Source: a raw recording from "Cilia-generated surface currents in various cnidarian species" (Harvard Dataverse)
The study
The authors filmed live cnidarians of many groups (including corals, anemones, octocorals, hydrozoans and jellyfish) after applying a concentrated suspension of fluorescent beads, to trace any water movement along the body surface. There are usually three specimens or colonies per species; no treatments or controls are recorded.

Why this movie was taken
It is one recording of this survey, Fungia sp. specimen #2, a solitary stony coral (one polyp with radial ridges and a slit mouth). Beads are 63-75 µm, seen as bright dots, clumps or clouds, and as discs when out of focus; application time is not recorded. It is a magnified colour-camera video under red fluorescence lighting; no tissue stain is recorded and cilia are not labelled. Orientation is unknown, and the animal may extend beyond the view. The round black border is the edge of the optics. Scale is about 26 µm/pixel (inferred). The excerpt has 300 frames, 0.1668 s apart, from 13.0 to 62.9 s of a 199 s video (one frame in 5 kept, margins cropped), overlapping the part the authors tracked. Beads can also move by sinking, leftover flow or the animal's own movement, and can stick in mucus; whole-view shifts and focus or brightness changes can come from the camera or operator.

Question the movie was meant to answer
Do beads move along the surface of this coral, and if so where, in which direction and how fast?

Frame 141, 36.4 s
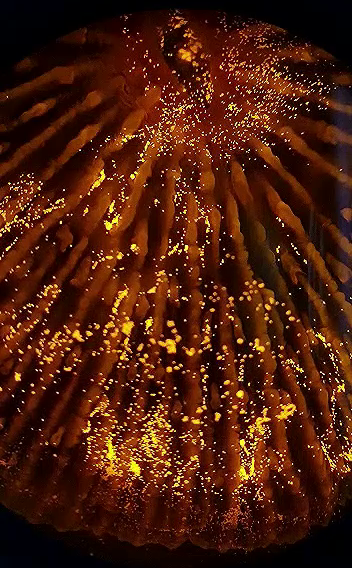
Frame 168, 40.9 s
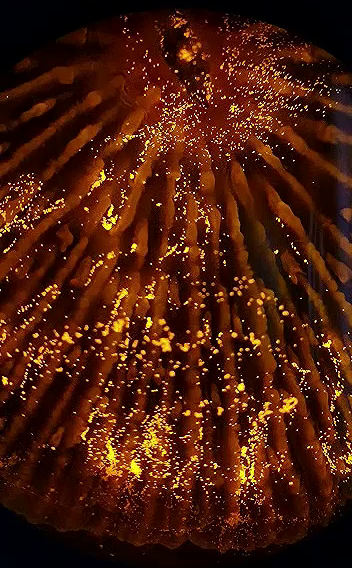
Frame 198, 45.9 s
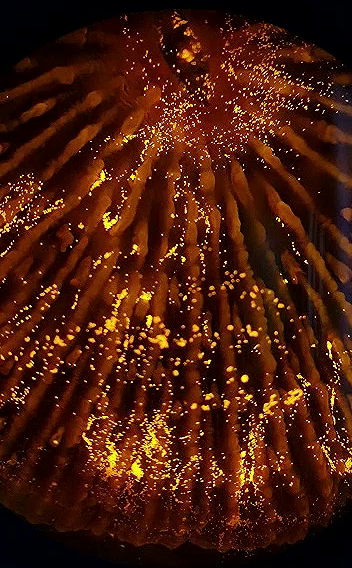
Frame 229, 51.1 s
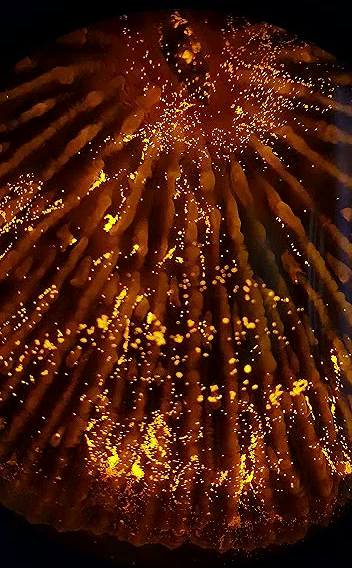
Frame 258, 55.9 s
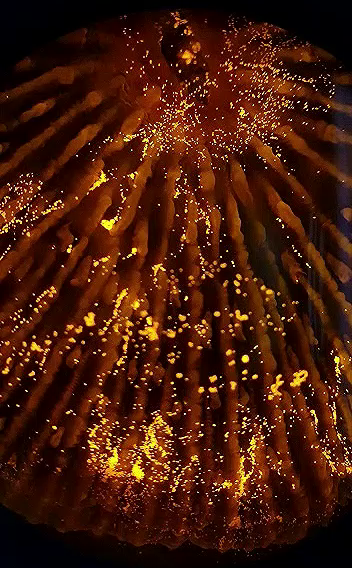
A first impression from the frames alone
Outward groove traffic runs beneath a mouthward-drifting load. Frames show small sharp beads moving outward between septa at about 0.15-0.18 mm/s while rounded clumps above the same area drift mouthward at about 0.02-0.06 mm/s. A radial file passes beneath a rounded clump going the other way (about 37-46 s), and a second group slips past another clump around 46-51 s. The septa stay fixed, so this is not camera drift. Ciliary export along the tissue with replacement water returning above would give this pattern, and could recycle water or food toward the mouth. That cause is inference; an independent bulk or surface-film current could produce the upper motion.

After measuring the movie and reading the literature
Beads above a coral drift in a swirl
In one film, small sharp beads run outward along the grooves of a mushroom coral while blurred beads over the same area drift separately, but that blurred layer sweeps sideways and moves toward the mouth on only one side, so it looks more like a slow swirl in the shallow dish than water the coral draws back to its mouth, although its cause was not tested.

A mushroom coral moves particles outward along its tissue. In this one film, sharp beads run outward in grooves between septa while blurred beads over the same area move differently. The first reader read the blurred load as possible replacement water. The tests that would settle this, bead height, cilia arrest or a bare-skeleton control, and a view of the whole dish, cannot be run here, so no cause is shown.

What is seen: a file of sharp beads runs outward, disappears beneath a clump moving the other way, and beads appear beyond it (1 event followed). Septa stay fixed to about half a pixel. Right of centre, 34 of 38 blurred tracks move mouthward and 93 of 155 sharp tracks outward. The fast groove lane has a median of 0.13 mm/s, the blurred beads about 0.03-0.05. Most sharp beads near the discs are slow, and 31% of those segments are mouthward.

What was missed: the blurred layer is mouthward only there. At far left 0 of 10 tracks are mouthward and 9 of 10 go outward. Rafts there slide left and down together across the septa, and an independent detector gives the same profile with few tracks. The layer has a net curl of about -0.015 to -0.019 /s; rotation explains 54% of its motion and a mouth-centred flow 7%. At right it speeds up while median groove outflow falls, though the fastest groove beads do not slow.

Against my reading: divergence near zero does not exclude radial inflow, because simulated inflow gives overlapping intervals. The dimmest 25 tracks show no clear swirl. On the left, sharp and blurred beads share a direction, so a swirl partly driven by the coral is possible. The Methods say beads were made near-neutral to avoid floating.

The other two specimens show outward sharp flow (87% of 1286 and 66% of 793 tracks). Their few blurred beads give no consistent mouthward drift, a weak negative.

The set-up, 1-2 cm of water in a glass container with beads pipetted into surface water or mucus, makes a dish swirl plausible. That is inference. The source paper (PMC13111671) reports both directions, mostly outward, and does not discuss height in passages read. Layered flow over ciliated coral is known from Porites.

Judgement: observation confirmed in its sector, radial recycling not supported, a swirl of dish water most likely (65%), partly coral-driven circulation still open.

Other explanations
1. Radial, cilia-driven replacement flow to the mouth (first reader): about 12%. For: 34 of 38 blurred tracks mouthward above outward groove traffic in one 20 deg sector. Against: 0 of 10 mouthward at far left; leftward sweep across the middle; radial model R2 0.07; no repeat in 2 films (weak). Not excluded by the divergence test.
2. Whole-dish horizontal recirculation driven partly by the coral's uneven outflow: about 18%. For: left-flank sharp outflow is the fastest (median 0.096 mm/s early) and the blurred layer exits there too, in a similar direction. Against: the blurred layer accelerates while median outflow falls. Untestable in this field of view.
3. Mucus raft dragged by the coral: about 5%. For: clumps keep shape. Against: separate discs and rafts move together across septa.
4. Camera motion: excluded by fixed septa. One layer only: unlikely at centre-right, from the occlusion.

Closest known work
Nearest: PMC13111671 (opened): this dataset; outward-dominant plus mouthward Fungia transport. What is left as new: only that in this one film much of the mouthward motion of blurred beads belongs to a separate layer. PMC7200650 (opened): Porites lutea, cilia-driven vortices 200-500 um across under separate plane-parallel imposed flow, side view, with ciliary arrest; same layered idea, but has height and control. PMC13319206 (opened): black-coral ciliary vortices, some counter-rotating between polyps; other group and scale. PMC12377810 (abstract opening only, not opened): pulsating corals' ejected flow balanced by incoming flow; tentacle pulsation, not a stony coral.

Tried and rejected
My earlier draft used zero divergence as strong evidence against a return flow; the simulated positive control showed too little power, so it is demoted. The strict dim subset (N=25) does not show the swirl clearly. A detector with size-ratio above 3 found no discs even in the main movie, so its empty results were discarded. Gaussian width fitting kept 3 discs and was replaced by half-max radius. Early disc counts include stuck clumps and partly blurred beads. Mouth centre was placed by eye (y 60, x 185).
Could projection, averaging or excerpting produce it? The view from above removes height: it cannot create the occlusion, but it makes two layers look like one counter-flow. Segment averaging cannot create opposite slopes, which are visible in raw kymographs. The excerpt is 50 of 199 s, and the swirl changes over it, so its long-term course is unknown.

